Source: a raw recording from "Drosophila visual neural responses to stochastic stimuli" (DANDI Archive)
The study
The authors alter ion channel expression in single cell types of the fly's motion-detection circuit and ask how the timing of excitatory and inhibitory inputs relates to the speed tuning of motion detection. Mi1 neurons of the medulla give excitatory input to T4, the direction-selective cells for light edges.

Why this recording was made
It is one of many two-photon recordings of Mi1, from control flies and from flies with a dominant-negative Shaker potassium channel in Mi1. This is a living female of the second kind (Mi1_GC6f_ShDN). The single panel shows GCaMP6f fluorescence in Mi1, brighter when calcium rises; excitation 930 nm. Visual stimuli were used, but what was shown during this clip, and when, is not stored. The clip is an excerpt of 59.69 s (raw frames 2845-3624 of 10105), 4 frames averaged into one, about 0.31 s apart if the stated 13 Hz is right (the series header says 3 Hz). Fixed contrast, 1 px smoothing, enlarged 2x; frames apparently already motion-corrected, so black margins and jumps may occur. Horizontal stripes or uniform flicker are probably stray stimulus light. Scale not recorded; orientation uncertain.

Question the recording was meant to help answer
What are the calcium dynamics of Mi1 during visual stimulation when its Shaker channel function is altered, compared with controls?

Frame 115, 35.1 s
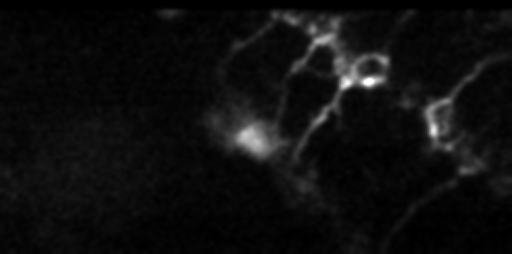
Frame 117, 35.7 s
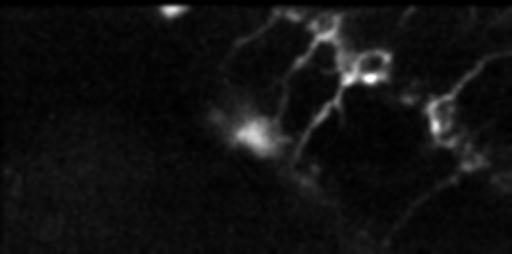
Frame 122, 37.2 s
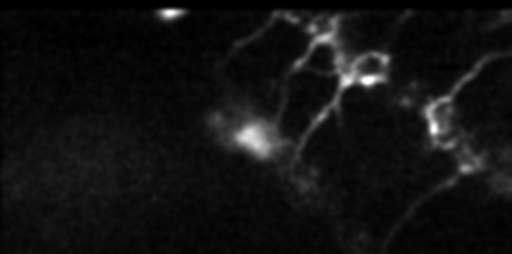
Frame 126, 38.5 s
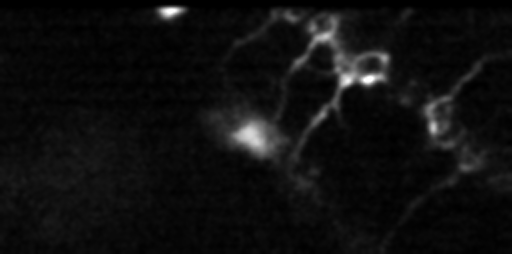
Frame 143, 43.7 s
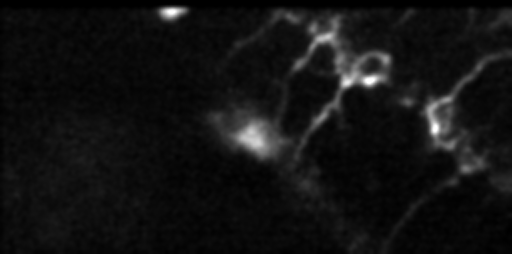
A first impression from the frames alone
A single labelled structure switches into a nearly ten-second calcium plateau and then decays over several seconds. Seen: the structure is dim at 35.1 s and partly at display saturation by 35.7 s. It stays bright through the end of one stimulus epoch, a whole rest and the next onset, begins to fall at 45.2 s and is back to dim by about 49.5 s, with little change of outline while its neighbours stay in place. Mi1 is described elsewhere as mostly graded, so a switch-like on-state that does not follow the light is not predicted by the background. Inference: a plateau potential or bistable depolarization, which a weakened transient potassium current might favour. Injury, poor calcium control or a different labelled cell would look the same. The structure is cut by the frame edge, which hides its identity.

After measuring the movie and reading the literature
A ten-second glow in an unidentified fly-brain spot
In one fly, one small unidentified structure at the edge of the picture became about nine times brighter within roughly a second, stayed bright for about ten seconds and then faded while its neighbours kept their place; one fully seen event cannot show which cell it is or whether the potassium-channel change caused it.

What is missing first: the cell is not identified, voltage was not recorded, the stimulus log is not stored and only 195 averaged frames of a longer recording can be seen. Cause and any Shaker link are therefore untested.

Seen: 1 structure in 1 fly, at the upper edge of the field, switches from dim to bright and stays so for about ten seconds. It rises at least 9-fold over 0.6-1 s, and falls with a time constant near 2.4 s. The flat top is real: 274 pixels that never reach display maximum show a 7-fold rise and a plateau steady to 8 percent. The clip opens on the tail of an earlier bright state, so this is 1 complete event and 1 partial one.

Could tissue moving explain it? The nearest neurite and two other arbors match before and after onset as well as in quiet stretches (0.98-0.999), and drop to 0.81-0.84 at a true plane shift later. The dim structure is already in place. Against this, the black margin shifts about 2 display pixels (1 raw pixel) at onset, the edge hides part of the structure, and neighbours dim somewhat while the spot fades. I keep 7 percent for movement. Averaging four raw frames can blur the rise but cannot make a ten-second plateau. The excerpt hides the start of the earlier event and how often it recurs. A single plane and the frame edge hide the cell.

The reader said it does not follow the light. That is too strong. It lasts 32 frames against a 33-frame cycle, with onset and decline 7 and 8 frames after stripe-off. It occurs in 1 of 5 complete cycles, and a match this close arises by chance about 9-15 percent of the time, so locking is not shown either.

Of 14 neighbour patches, 10 covary with the stripes and 4 do not clearly do so. Long bright runs occurred in 0 of 13 Mi1 patches of this clip, 0 of 64 in two other ShDN flies, 0 of 16 in the same fly's later clip (which misses the spot) and 1 of 47 in controls. These counts speak against a general ShDN effect, though one rare event could not establish or exclude it.

My leading guess is sustained activity of another labelled cell or of a Mi1 process, at about 40 percent. The nearest known result I opened is fixed-site, seconds-long calcium events in larval astrocytes. What remains new is one unidentified case in an adult. The source paper could not be opened.

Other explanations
The tests that would separate these cannot be run here: stimulus log, voltage or red-marker image, the other raw frames, and the structure's hidden part.
1. Bistable plateau favoured by ShDN, about 10 percent. For: steep and truly flat on-state, ShDN genotype. Against: 0 of 13 Mi1 patches in this clip and 0 of 64 in two other ShDN flies do it; 1 of 47 control patches passes the threshold; identity unknown.
2. Visual response of another cell to one stimulus of the sequence, about 20 percent. For: 32-frame duration against a 33-frame cycle, phases 7 and 8. Chance of a match within 1 frame is about 9 percent, within 2 about 15 percent, and I looked for this after seeing the trace. Against: 1 of 5 cycles.
3. Injury, photodamage or poor calcium control, about 15 percent. For: isolated, very large. Against: returns to baseline; earlier event.
4. Labelled non-neuronal process, about 8 percent. For: fixed-site glial events last seconds in larvae. Against: no sign of glial labelling.
5. Movement or registration, about 7 percent. For: margin change at onset, cut edge, neighbours dimming later. Against: neighbour match at onset, dim structure already there.
6. Display scaling or splicing, rejected: neighbours run on smoothly, unsaturated pixels show the same plateau.

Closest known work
Nearest opened: PMC7721441, larval Drosophila astrocyte calcium transients, half-width 5.5 +/- 2.3 s, recurring at fixed sites. Same: compact, seconds long, recurrent at one site. Differs: astrocytes, larva, GCaMP5a. What is left as new is only a case: a ten-second flat-topped event in an unidentified structure in an adult Mi1 recording.
PMC11452489 (opened): large calcium signals often reflect sustained depolarisation. Differs: mammalian cultured neurons, hundreds of ms.
PMC9884108 (opened): nonspiking antennal-lobe neurons with spatially restricted, odour-evoked calcium; no match for plateau, prolonged or sustained.
PMC8891015 (opened): Mi1 membrane potential in vivo during noise and ON edges; no ten-second states in the passages read.
PMC7655108 (opened) and PMC13211874 (opened, a check, no match): not relevant.
PMC10288323 (not opened): plateau potentials in an Aplysia neuron, abstract only.

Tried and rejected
Axial or in-plane shift as the cause. Saturation as the source of the flat top. Baseline spot-arbor correlation 0.28, which vanishes with background included (t about -1.0). First plateau detector, with margin and noise hits, replaced by one with injected controls. Its other hits: two in the main movie, brightest in the frames of the late plane shift; five in control rec_15982674, 2.1-3.1-fold, in Mi1 arbors. Withdrawn from my first draft: 'all identifiable Mi1 arbors keep cycling'. The ring had no clear period (autocorrelation 0.04) and the count is 10 of 14 patches.

